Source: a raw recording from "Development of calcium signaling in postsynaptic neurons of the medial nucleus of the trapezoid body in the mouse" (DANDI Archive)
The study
The authors image calcium in neurons of the MNTB, an auditory brainstem relay whose glycinergic neurons are each driven by a giant glutamatergic synapse, the calyx of Held. Slices come from mice aged one day to three weeks, spanning hearing onset at about day 12, and receive receptor agonists or trains of electrical stimuli.

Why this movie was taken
It is one of many recordings made to compare receptor responses across ages. Here AMPA, an agonist of AMPA-type glutamate receptors, is applied to a slice from a postnatal day 7 mouse, sex unrecorded. The time and dose are not stored. Widefield fluorescence of GCaMP, brighter as calcium rises. Left: fluorescence, fixed contrast, not bleach-corrected. Right: dF/F against each pixel's first 40 s, roughly bleach-corrected and smoothed, background not subtracted (black -4.4%, dark grey no change, white +13.1%). Paired light and dark edges there suggest tissue movement, slowly darkening cells may be bleaching, and bands or uniform shifts may be optical. Every second raw frame is shown, about 6 s apart, 0 to 594.9 s, pixels binned 4x4, motion uncorrected. Scale not recorded; the picture may be rotated or mirrored.

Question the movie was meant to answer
Does calcium in MNTB neurons at this age change when AMPA is applied and, if so, in which cells, when and for how long?

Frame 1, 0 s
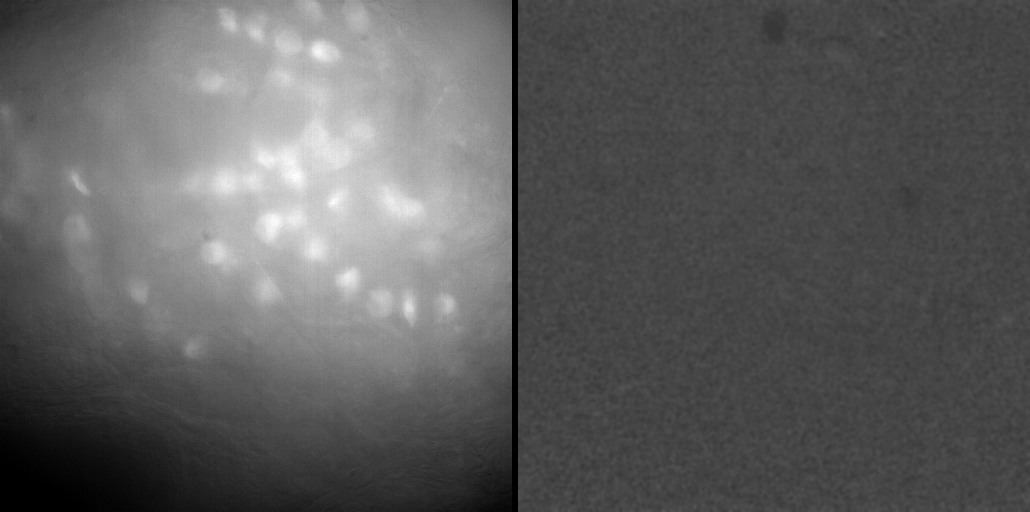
The GCaMP-filled bodies here are probably mostly principal neurons of the MNTB, some three dozen rounded somata clustered in the slice, with blurred ones lying deeper and a few narrow profiles that could be other cells or tilted somata. In the intact brainstem each principal neuron comes to be dominated by one calyx of Held, although extra excitatory inputs can persist around this age (PMC6722190). Calyceal glutamate opens AMPA and NMDA receptors; the neuron fires and releases glycine onto its targets. At P7, before hearing onset, that drive comes from spontaneous cochlear activity, which a slice lacks.

Bath AMPA bypasses the calyx. Its receptors would depolarise the soma, and calcium could enter through voltage-gated channels, through NMDA receptors if glutamate is also present, or directly: before hearing, synaptic AMPA receptors at this synapse are mostly GluA1-rich, calcium-permeable forms with almost no GluA2 (PMC6961283).

For now the population is at rest: dF/F is nearly flat, and the bright somata in the raw image reflect indicator content and focus as much as calcium. Two spots are exceptions, a soma at the top of the cluster and, more weakly, the elongated pair at its flank. Both sit below their own 40 s mean, so their calcium may fluctuate spontaneously during baseline, though a single frame cannot show that. Nothing yet indicates that AMPA has arrived.

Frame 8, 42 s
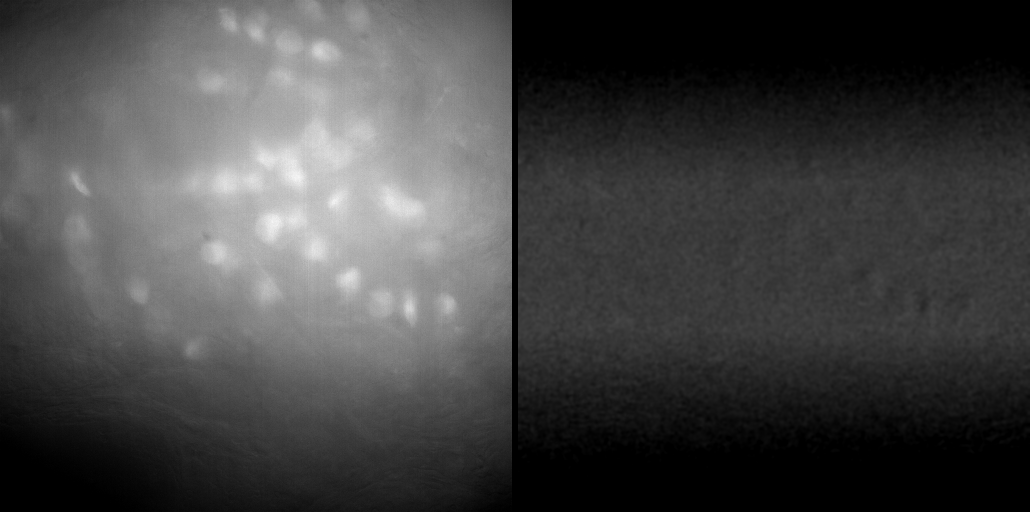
The MNTB neurons are still at rest, and no soma shows a calcium rise that could be called an AMPA response. Somata in the middle of the cluster stay level with the surrounding tissue in dF/F, so either the agonist has not reached them or its effect is still too small for GCaMP to report. The dark bands cross cells and empty neuropil alike and nearly vanish at 36 s before returning, so they are optical, not a fall in calcium; at 42 s they hide any small change in the uppermost neurons.

The two low spots at 0 s were level with baseline by 6 s and did not dip again, which leaves little evidence for the repeated spontaneous fluctuation I suggested. From about 30 s, faint dark and light edges appear beside the narrow profile and its neighbours at the lower flank, probably because the slice is shifting slightly, perhaps as perfusion disturbs it.

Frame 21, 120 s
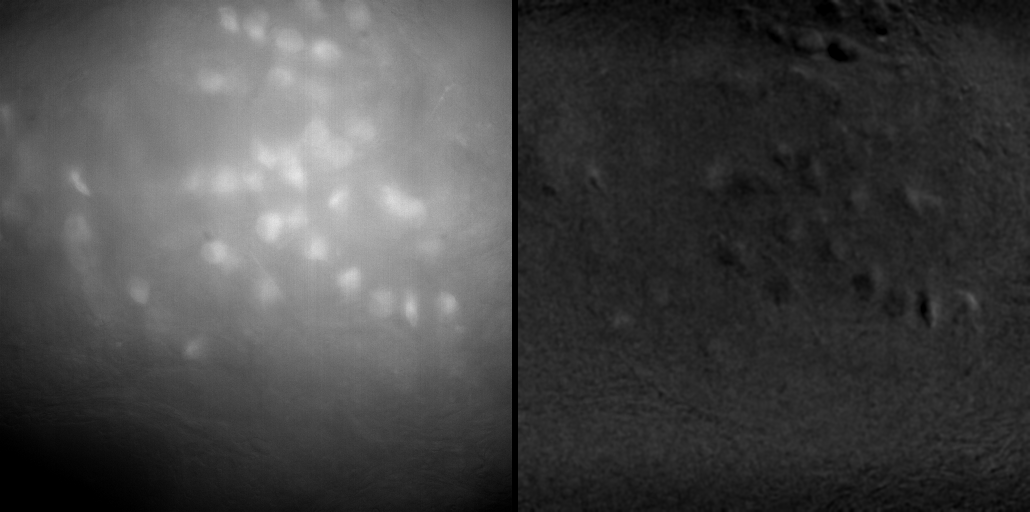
The MNTB neurons still show no calcium response to AMPA: through two minutes no filled soma, and no group of somata, brightens as a whole. A depolarising agonist reaching the slice should raise calcium across many principal neurons within seconds, so effective AMPA has probably not yet arrived, although a response too small for GCaMP cannot be excluded.

Instead, several somata in the centre and along the lower flank darken gradually from about 54 s, ending roughly 1% dimmer than the neuropil around them. One uppermost soma, among the brightest at the start, dims as a whole and faster, to about 2% below its surroundings, without an equal bright partner. That slow, graded course fits indicator bleaching faster in GCaMP-rich cells than the overall correction allows for, perhaps with focus drift; a fall from raised calcium in the uppermost cell is possible but unsupported.

The slice is also shifting. Dark and light edges strengthen around other uppermost somata and the narrow profile, and fibre-like texture appears in tissue without filled cells. The bright rim on the soma beside that profile is therefore probably displacement, not calcium entry.

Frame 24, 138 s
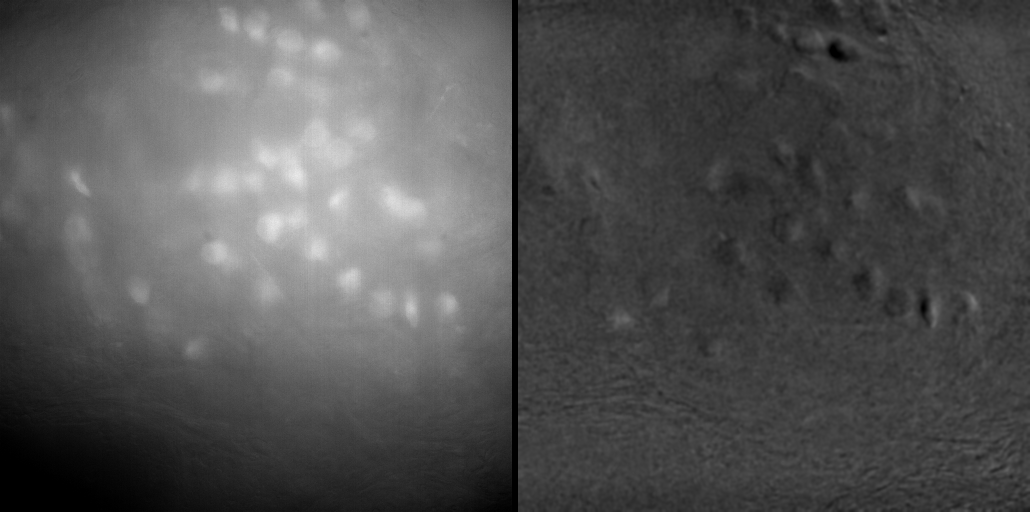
The MNTB principal neurons as a population still give no recognisable AMPA response. Between 132 and 138 s dF/F lifts by a little under 1% across the whole field, about as much in the cell-poor tissue below the cluster as around it, while the central and lower-flank somata stay as dim as, or dimmer than, the neuropil around them. Calcium entry driven by somatic AMPA receptors should make filled somata stand out, so this even lift is more likely a change in illumination or focus, although weak calcium entry into fine or out-of-focus processes could contribute.

One small, diffuse patch beyond the sparse somata at the cluster's side behaves differently. Its excess over the adjacent tissue doubles from about 0.7% at 120 s to 1.4% at 138 s, and the rise is quickening. It has no obvious dark partner, so a deep cell or process is probably already gaining calcium there, although no distinct soma shows in the raw image and some slow drift may add to it. Displacement edges persist around the uppermost somata and the narrow profile.

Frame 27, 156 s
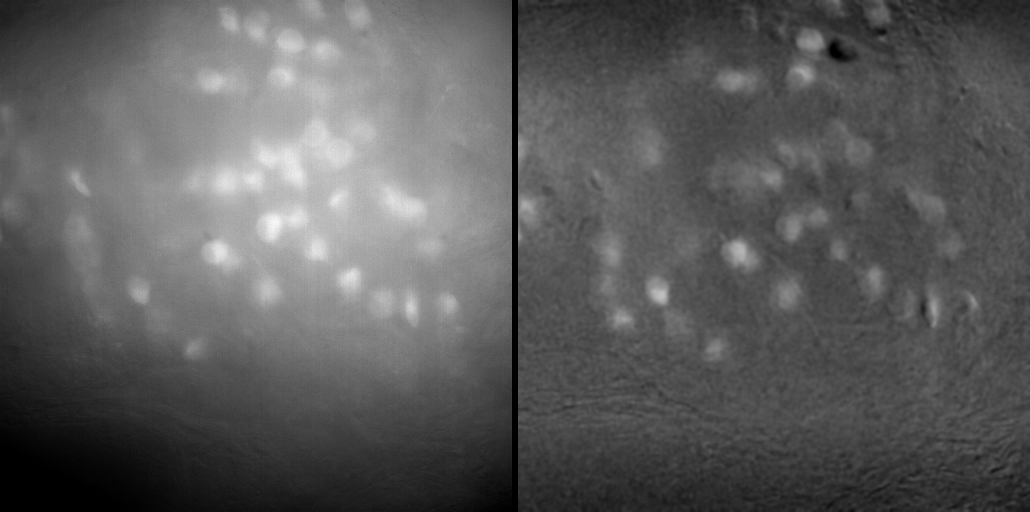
The MNTB neurons have begun to respond to AMPA. At 150 s calcium is rising in a few somata on the sparse side of the cluster and, just as early, in four of the uppermost ones. By 156 s it is up in most of the responding somata across the nucleus, including central cells that had been darkening. Whole somata brighten without dark partners, to as much as 8% above baseline and typically about 2% above the surrounding tissue, so this is not displacement.

Both leading groups lie at the edge of the cluster, so the stagger may reflect AMPA reaching its margin first, with cell depth and receptor or calcium-channel density adding variation. The far end of the lower flank lags; the narrow profile there gains signal but is still edge-dominated. Depolarisation opening voltage-gated calcium channels is one likely route, and direct entry another, because AMPA receptors at this synapse largely lack GluA2 before hearing (PMC6961283); the movie cannot separate them. The surrounding tissue's smaller rise may combine scattered somatic light with responding processes.

The faint side patch was probably an early-responding deep cell or process, as it kept brightening, to about 3% above its surroundings at 150 s, before its neighbours joined.

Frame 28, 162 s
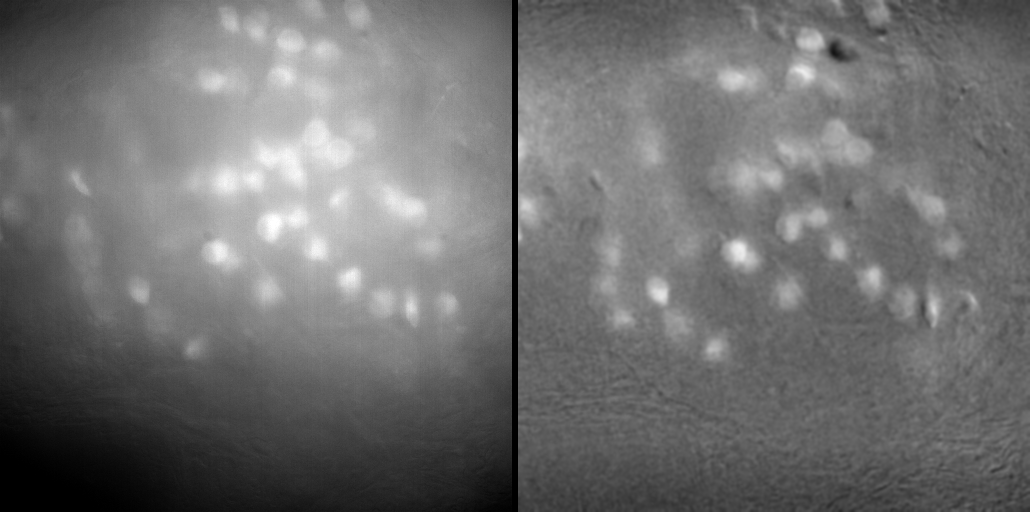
AMPA's action has reached nearly every neuron that will visibly respond: about two dozen of the three dozen filled cells stand out from the tissue, typically by 3 to 4%. Calcium gains most in cells that were weak or silent at 156 s: the paired somata in the upper centre, the blurred central group, and several neurons along the lower flank, where a soma beside the narrow profile now brightens as a whole. Sparse-side and upper cells gain little more, and some lose contrast. The earliest cells were therefore the sparse-side and uppermost ones, the later ones the upper centre and lower flank, with half-rise times spread over little more than 10 s. Agonist entering from the margin could produce this, though depth and differences in excitability could also stagger the cells.

The early cells' levelling off may reflect calcium entry coming into balance with extrusion, receptor desensitisation, or inactivation of calcium channels.

The whole field also lifts, even where there are few cells, so part of each soma's gain is shared light or an optical shift. A few compact, bright cells, including one between the centre and the flank, gain nothing beyond that lift. The flank's narrow profile probably responds despite its edges; the outermost soma shows no clear rise.

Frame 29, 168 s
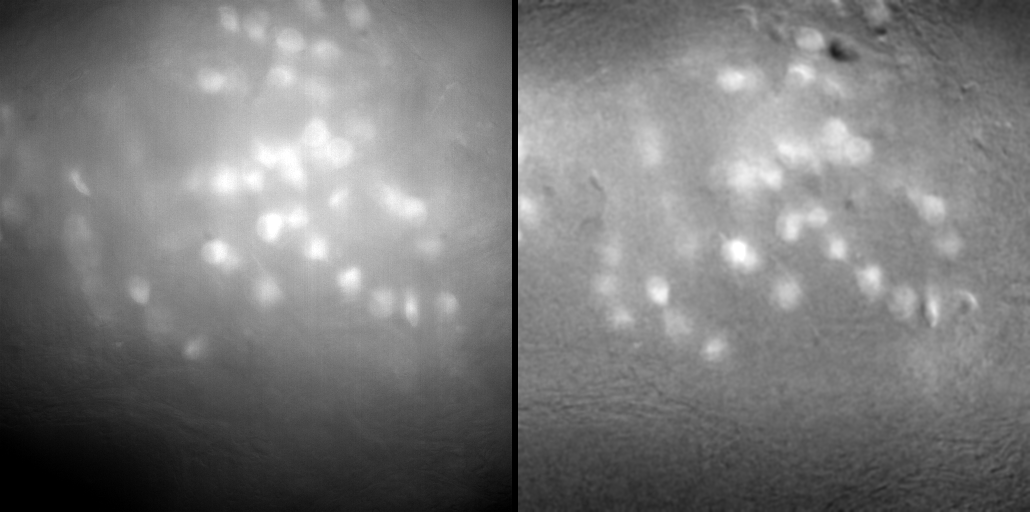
The AMPA response is near its peak, and the neurons are no longer changing together. Calcium still creeps up in the upper-centre pair, much of the blurred central group and the lower flank, which gain slightly more than the tissue around them, while no new group of somata joins. The early cells are already past their maximum: several sparse-side somata lose 0.5 to 1% against adjacent tissue, and two uppermost ones about 1%. Entry is therefore being overtaken by extrusion first where it began first, as receptor desensitisation or calcium-channel inactivation would allow.

A diffuse lift surrounds the central cells and extends toward the sparse side, where it is clearly larger than in the cell-poor tissue beyond the flank. Calcium in dendrites and deep, out-of-focus neurons, with scattered somatic light, probably supplies that excess, while the smaller rise in tissue with few cells leaves room for an optical contribution. A dark band is strengthening over the uppermost somata and the empty tissue alike, so their absolute dimming is optical, but their loss of contrast within the band suggests that some calcium is being cleared.

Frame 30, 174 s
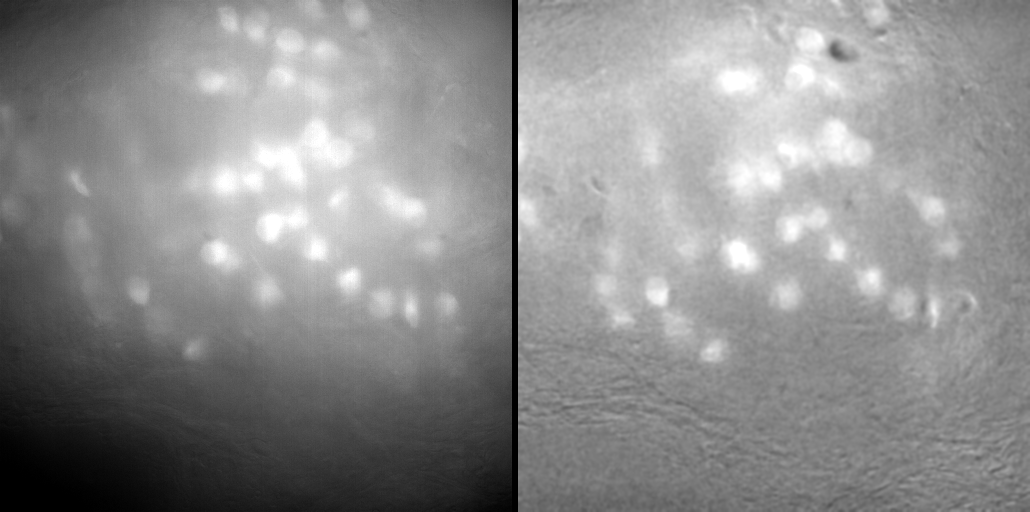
The principal neurons remain well above rest, but their calcium response to AMPA has passed its peak. Filled somata across the nucleus stay raised, nearly all above half their maximum, with no clear new recruits; yet about half lose contrast against the tissue within these 6 s and almost none gain. The sparse-side and uppermost early responders fall fastest, while the upper-centre pair, the lower sparse-side cells and parts of the lower flank hold. Removal is thus beginning to exceed entry in some cells and to balance it in others.

The uppermost somata look bright again because the dark band over them fades and the cell-free tissue beside them lifts too, not because they gained calcium. The lift in the surrounding tissue continues, to 8 or 9% between the nucleus and the sparse side but only 4 or 5% beyond the flank. Its evenness in cell-poor areas suggests an optical part, and its excess near the neurons suggests scattered and out-of-focus calcium signal.

The narrow profile keeps a gain that its paired edges alone do not explain, so it probably responded; the outermost soma still shows only a crescent. Fibre texture strengthens below the nucleus as the slice continues to move.

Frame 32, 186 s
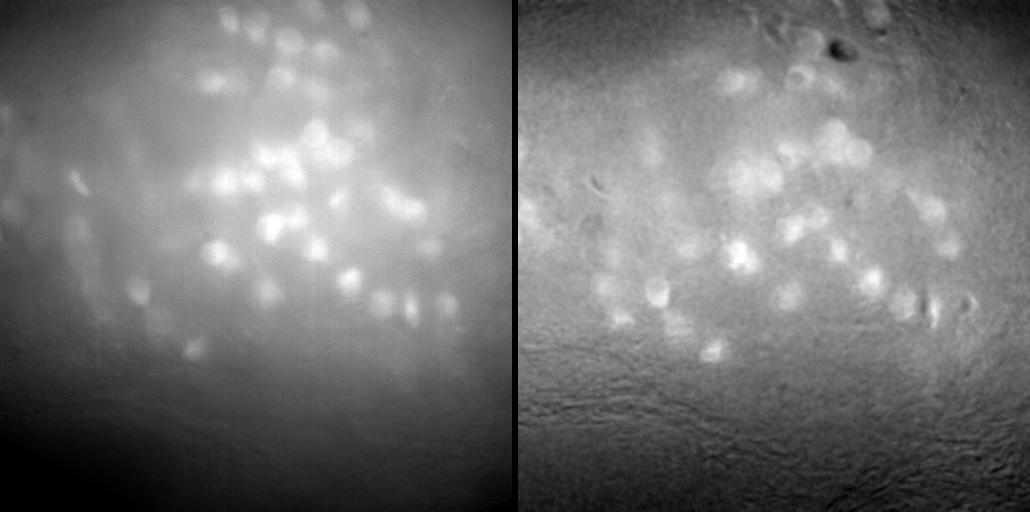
The AMPA response is now clearly declining, but unevenly. Since 174 s about three quarters of the responding somata have lost contrast against adjacent tissue and none has gained. The leading cells have gone furthest: a sparse-side soma and three of the uppermost have already lost half or more of their peak. The isolated soma below the centre and the pair above it also stand out progressively less. Somata along the lower flank beside them, and the lowest sparse-side one, stay bright, and no new cells join. Extrusion is therefore overtaking entry sooner in some cells, through receptor desensitisation, calcium-channel inactivation or falling agonist; the movie cannot say which, and focus drift may add to it.

Some uppermost somata are becoming rims around dimmer centres. This began at 180 s, before a dark band covered them at 186 s, and they lose contrast even against tissue within the band, so a calcium decline or movement adds to the optical dimming. A similar band darkens the cell-poor tissue below the nucleus, where stronger fibre texture shows continued movement; that darkening does not indicate calcium clearance.

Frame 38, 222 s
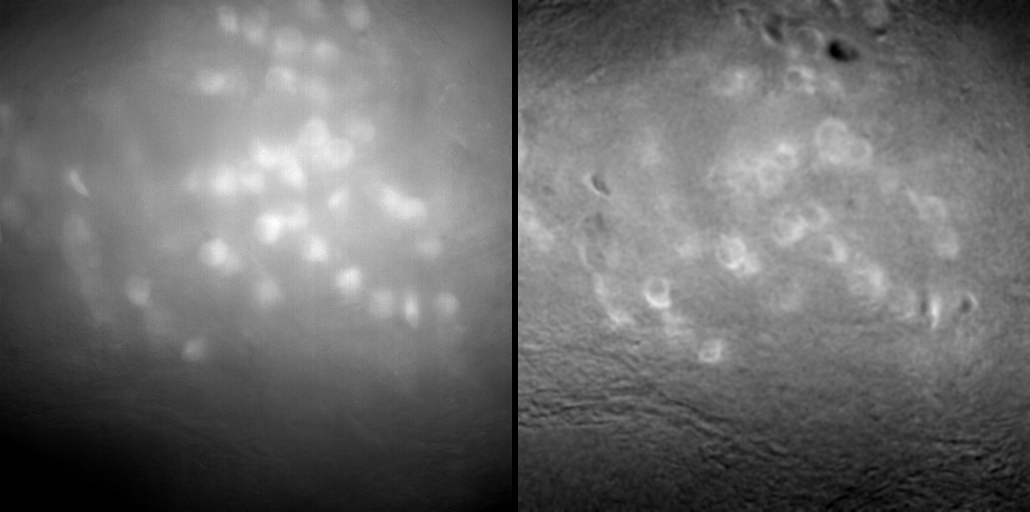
The principal neurons are losing the AMPA-evoked calcium signal. The uneven easing seen at 186 s is now a gradual, population-wide decline that includes the lower-flank somata that were still holding: the typical soma is at about a third of its peak contrast, after about 50 s above half-maximum. The isolated soma below the centre almost merges with the tissue, and the central group and paired somata fade from solid discs. This loss continues from 192 to 210 s, while the dark band below the nucleus is lifted, so the band's return at 216 s cannot explain it. Extrusion and buffering are probably overtaking entry as receptors desensitise, calcium channels inactivate or agonist leaves; bleaching may contribute.

Many somata keep bright rims around dimmer centres, notably the upper pair and several sparse-side cells. Nearly complete rings argue against sideways displacement alone, and the raw outlines of many of these cells have grown while their edges stay about as sharp, by about 14% in area for the typical soma since before the response. Ion and water entry during AMPA-receptor activation could swell them so; an axial shift remains possible, because some cells do not enlarge. Rim brightness is therefore not a reliable measure of remaining calcium.

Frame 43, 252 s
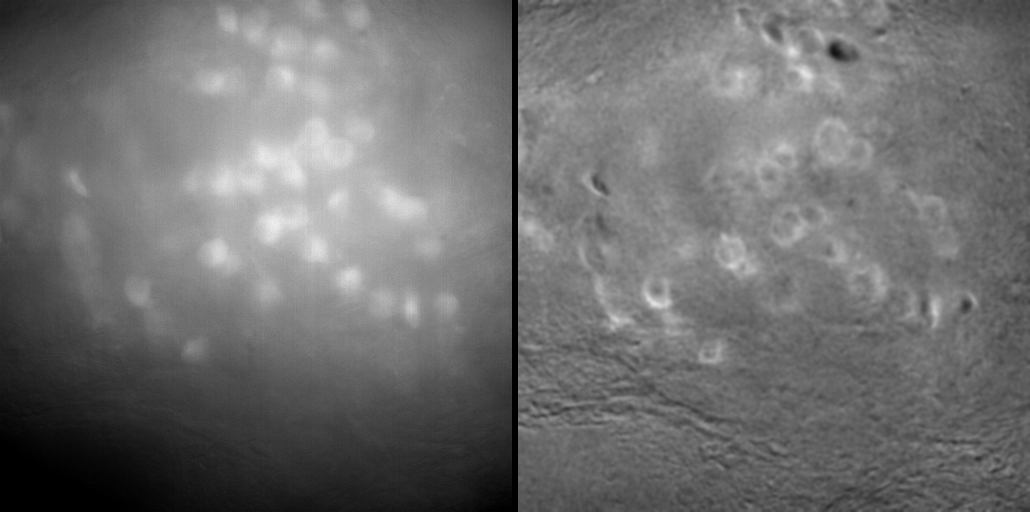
The principal neurons continue to lose AMPA-evoked calcium, but slowly, with no population-wide second rise and no new responders. Soma interiors in the central group, the pair below it and the lower flank sink toward the level of the surrounding tissue. The isolated soma below the centre is now level with it or slightly darker. This gradual fall is present at 234 and 240 s, when the dark bands lift, so their return at 246 s does not explain it. One upper soma is an exception, gaining about 1% against its surroundings from 222 to 234 s, but mainly as a crescent along one side of an enlarging outline, so movement or swelling is likelier than renewed calcium entry.

As the interiors fade, rims persist and become more distinct in cells across the nucleus. That separation makes residual calcium an unlikely sole cause, since the early response filled whole somata. The typical outline is now about 20% larger in area than before the response, with little loss of sharpness. Swelling would push cytoplasm beyond each cell's former outline while diluting GCaMP inside, and fits well; an axial shift bringing wider cross-sections into focus could look similar. Bleaching may also darken the interiors, so how far calcium has returned to rest remains uncertain.

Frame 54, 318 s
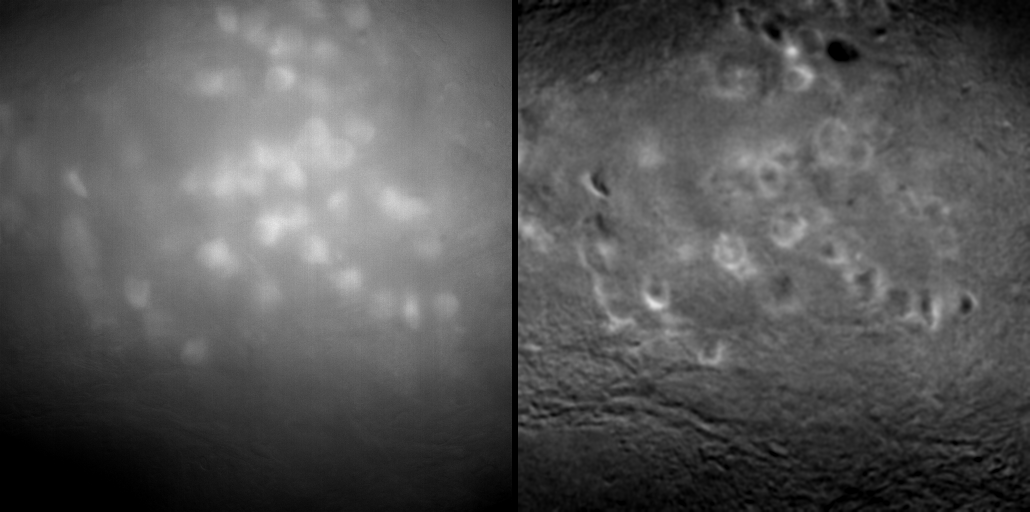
The principal neurons show no new calcium response to AMPA, and most of the evoked rise has now gone. Somata along the lower flank and below the centre continue to darken gradually, and the isolated soma, only level with or slightly darker than the tissue at 252 s, becomes distinctly darker by 294 to 306 s, before the field edges dim sharply at 318 s. Falling below baseline is more than calcium clearance alone would readily explain, so bleaching, GCaMP dilution by swelling or a focus shift probably contributes. A few sparse-side and central somata stay brighter than their surroundings, perhaps with some calcium still raised.

Rims persist as outlines go on growing, to about 30% more area in the typical soma. Two sparse-side cells now show U-shaped or crescent edges: the tissue there has moved most, by about 3 px, but their raw outlines have also clearly expanded, so displacement and probable swelling act together. A diffuse patch on that side strengthens slowly from about 276 s, where the raw image holds a faint blurred body. A deep neuron is probably drifting toward focus, although a slow calcium rise in it is possible.

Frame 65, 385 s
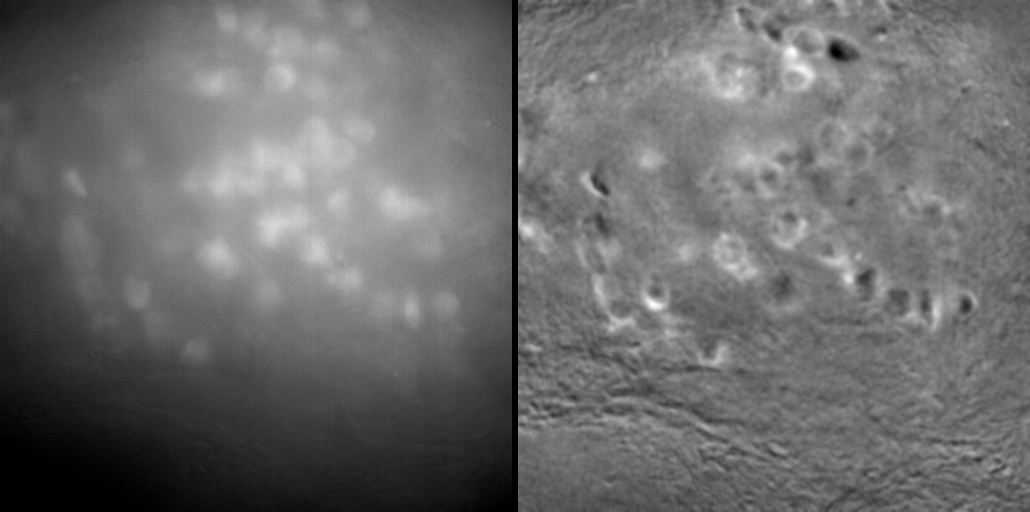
The principal neurons have settled into a slow, late phase: no soma starts a new calcium rise, and the evoked response does not return. Several lower-flank somata and parts of the central group continue to darken against the adjacent tissue. One flank soma gains a bright edge on one side as its dark centre deepens, so movement or refocusing probably accounts for part of its loss, alongside bleaching. The isolated soma below the centre stays dark, with little sign of recovery.

The rims barely change over this minute, and the enlarged raw outlines do not shrink, the typical one staying about a third larger in area than before the response. Swelling that reversed as AMPA left should shrink them, so these neurons are either lastingly swollen or sit at a changed focal level; the movie favours swelling where edges stay sharp, but cannot exclude the other. One sparse-side soma keeps a raised interior as well as a rim, and may hold residual calcium. The diffuse patch nearby no longer strengthens clearly, which weakens the case for a continuing calcium rise there. The uppermost somata's gain at 385 s accompanies a field-wide lift and is largely optical.

